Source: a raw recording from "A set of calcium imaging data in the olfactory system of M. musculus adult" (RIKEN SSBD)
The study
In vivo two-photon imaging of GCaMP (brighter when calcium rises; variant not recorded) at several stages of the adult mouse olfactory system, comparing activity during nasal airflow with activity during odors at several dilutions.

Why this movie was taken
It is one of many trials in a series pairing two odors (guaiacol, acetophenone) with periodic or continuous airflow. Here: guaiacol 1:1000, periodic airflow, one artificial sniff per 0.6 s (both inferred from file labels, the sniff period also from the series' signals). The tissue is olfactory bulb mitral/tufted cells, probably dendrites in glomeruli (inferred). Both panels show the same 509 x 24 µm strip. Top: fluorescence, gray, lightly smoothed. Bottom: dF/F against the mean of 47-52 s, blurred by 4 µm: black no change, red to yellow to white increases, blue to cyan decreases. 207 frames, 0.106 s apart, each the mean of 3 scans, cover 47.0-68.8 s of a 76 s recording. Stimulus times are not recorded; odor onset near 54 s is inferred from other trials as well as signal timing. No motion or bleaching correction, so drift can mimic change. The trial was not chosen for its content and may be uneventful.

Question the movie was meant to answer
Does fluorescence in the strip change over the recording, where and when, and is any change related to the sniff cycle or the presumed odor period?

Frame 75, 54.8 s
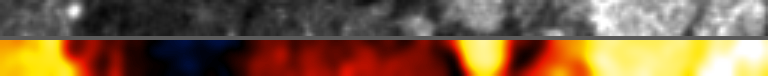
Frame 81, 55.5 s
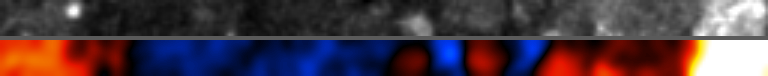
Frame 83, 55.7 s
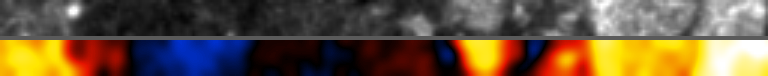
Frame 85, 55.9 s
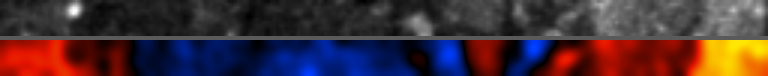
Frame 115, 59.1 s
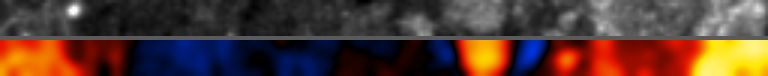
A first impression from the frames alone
Far-end adaptation shortens each guaiacol pulse as well as shrinking it. Seen: in frames taken near the bright neuropil's peak (56.3, 56.9, 57.6, 58.1, 58.7, 59.4, 60.0, 60.7 s) the far end falls from very strongly raised to about baseline. Yet at its own early phase, 59.1 s, it is still strongly raised while the neuropil is between pulses. The late part of the response is thus lost more completely than the early peak, turning a nearly continuous response into brief early pulses that become separated in time from the neighbour's. Inference: growing feedback inhibition, presynaptic depression or receptor adaptation could truncate the tail, which would sharpen timing differences between glomeruli. The sampled phases are not perfectly matched.

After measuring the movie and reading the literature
Repeated smelling trims each pulse's tail
While a mouse brain region receives a smell in rhythmic puffs, one patch of nerve-cell branches answers first with a nearly continuous glow, and over about six seconds the later part of each response fades faster than its early peak, leaving shorter pulses, while a neighbouring patch keeps the same pulse shape.

The cause could not be tested: these files offer no input imaging, no block of inhibition, no other guaiacol dilutions and no separation of odor from airflow. What follows is about the response shape.

In this strip of olfactory bulb, guaiacol arrives in pulses every 0.6 s. The reader claimed that far-end tufts not only weaken but also respond more briefly. Measuring every pulse confirms it. From the second to the ninth pulse the peak falls to 0.47 of its value, while the level 0.2 s later falls to 0.20. Width above rest halves, from about 0.50 to 0.25 s, and the trough drops to rest, so a nearly continuous response becomes separate pulses. Two other guaiacol-driven regions show no such trend in 3 of 3 guaiacol movies.

The tail/peak ratio falls in 5 of 6 movies of this strip, the exception being acetophenone with continuous airflow, where the peak did not adapt. But the stricter measure, width above the line joining troughs, clearly falls only in the 2 periodic guaiacol trials. With acetophenone the change is mostly a lost pedestal.

Two parts of the original account need correction. Peak-to-trough height barely changes; a pedestal and shoulder disappear. And the peak does not move, leading the neighbour's by 0.14-0.17 s throughout. Correlation with the neighbour is flat in this trial but falls in the other two guaiacol trials, so sharper separation is only partly supported.

Clipping and a simple scaled or exponentially sliding pulse do not explain the periodic guaiacol trials. Scan averaging, smoothing and excerpting treat all pulses alike. Indicator saturation may exaggerate early width: near-complete saturation erases the trough-line change and the continuous-flow guaiacol case, but tail/peak still falls in both periodic guaiacol trials.

The best reading (inference, about 45%) is an early stimulus-locked component that persists and a later component that adapts within about 2 s. The adapted pulse resembles this region's pre-odor air pulse, and tail loss is larger with periodic airflow within each odor. Against it, air-only pulses after acetophenone are large and not brief, another region shortens under continuous flow, and airflow pattern is confounded with how much each trial adapts.

The nearest opened paper, PMC4672005, shows that repeated sniffs lower and slightly delay mitral/tufted responses; PMC8059884 shows diverse adaptation of glomerular input. I found no pulse-by-pulse tail loss with fixed peak lead. The source paper was not located. One strip, probably one mouse: a repeatable new case of a known kind.

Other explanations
1. Loss of a slow pedestal under a roughly fixed pulse (about 25% as the main cause). FOR: peak-to-trough height is constant; widths above the trough line hardly change in 98, 99, 100. AGAINST: in 103/104 fixed pulses with gain loss or an exponential pedestal predict 0.26 +/- 0.02 s, not 0.365 falling to 0.26, and BIC prefers shape change (158.6 vs 203.7 or more). But BIC also prefers shape change in N of 103, so it is weak evidence; a non-exponential pedestal is not excluded.
2. GCaMP saturation broadening early pulses (about 15%). FOR: early pulses are brightest; inverting near-complete saturation removes or reverses the trough-line width change and abolishes tail loss in 101. AGAINST: tail/peak still falls in 103/104 in every model tried (smallest change 0.46 to 0.29); at about 150 units width is 0.26 s in 103 but 0.33 in 98 and 0.35 in 101.
3. Growing inhibition, from the neighbour or local (about 10% as sole cause). FOR: N peaks while F loses its tail. AGAINST: N is constant from pulse 2 while F keeps falling, and F shortens in 99 where N fades. Interneurons not imaged.
4. Clipping, drift, focus or frame choice (under 5%). AGAINST: unclipped pixels, region halves, replicate, constant neighbours.

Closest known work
NEAREST: PMC4672005 (opened): awake mouse mitral/tufted spikes, sniff 1 vs sniff 7. Same: repeated sampling reshapes the within-sniff profile. Differs: reports lower amplitude and delays of a few ms (sharp responses about 15 ms), no pulse-width or tail measure in the passages read; here the peak lead over the neighbour is constant and the tail is lost.
PMC8059884 (opened): glutamate onto mitral/tufted tufts. Same: glomeruli adapt differently over successive inhalations; tonic and inhalation-linked parts; coherence with inhalation drops as concentration rises. Differs: adaptation scored by amplitude, durations from averaged inhalations; no pulse-by-pulse width in passages read.
PMC6597857 (opened): inhalation-linked durations by cell type at 0.25 Hz, chosen to minimise adaptation.
PMC3610170 (opened): mentions a habituation parameter with sniff number; passages read do not measure shortening.
PMC12236928 (opened): no matching measurement in passages read.
PMC3237116, PMC13348895: tried, not in the open collection. PMC3027679: search abstract only.
LEFT AS NEW: pulse-by-pulse tail loss at a fixed peak lead in one region beside an unchanged one.

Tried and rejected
Fixed-shape gain and exponential-pedestal models (rejected for 103/104). Clipping. Subregion mixture. Progressive phase advance: peak lead constant, though the first-harmonic lead rises (0.10 to 0.12-0.14 s) because the tail is lost. Growing decorrelation: F/N correlation does not trend in 103, though it declines in 104 (0.27 to 0.12) and 101 (0.73 to 0.50), so this is mixed. Brief air-locked pulse as a general template: contradicted by post-acetophenone pulses. GCaMP saturation not fully excluded.

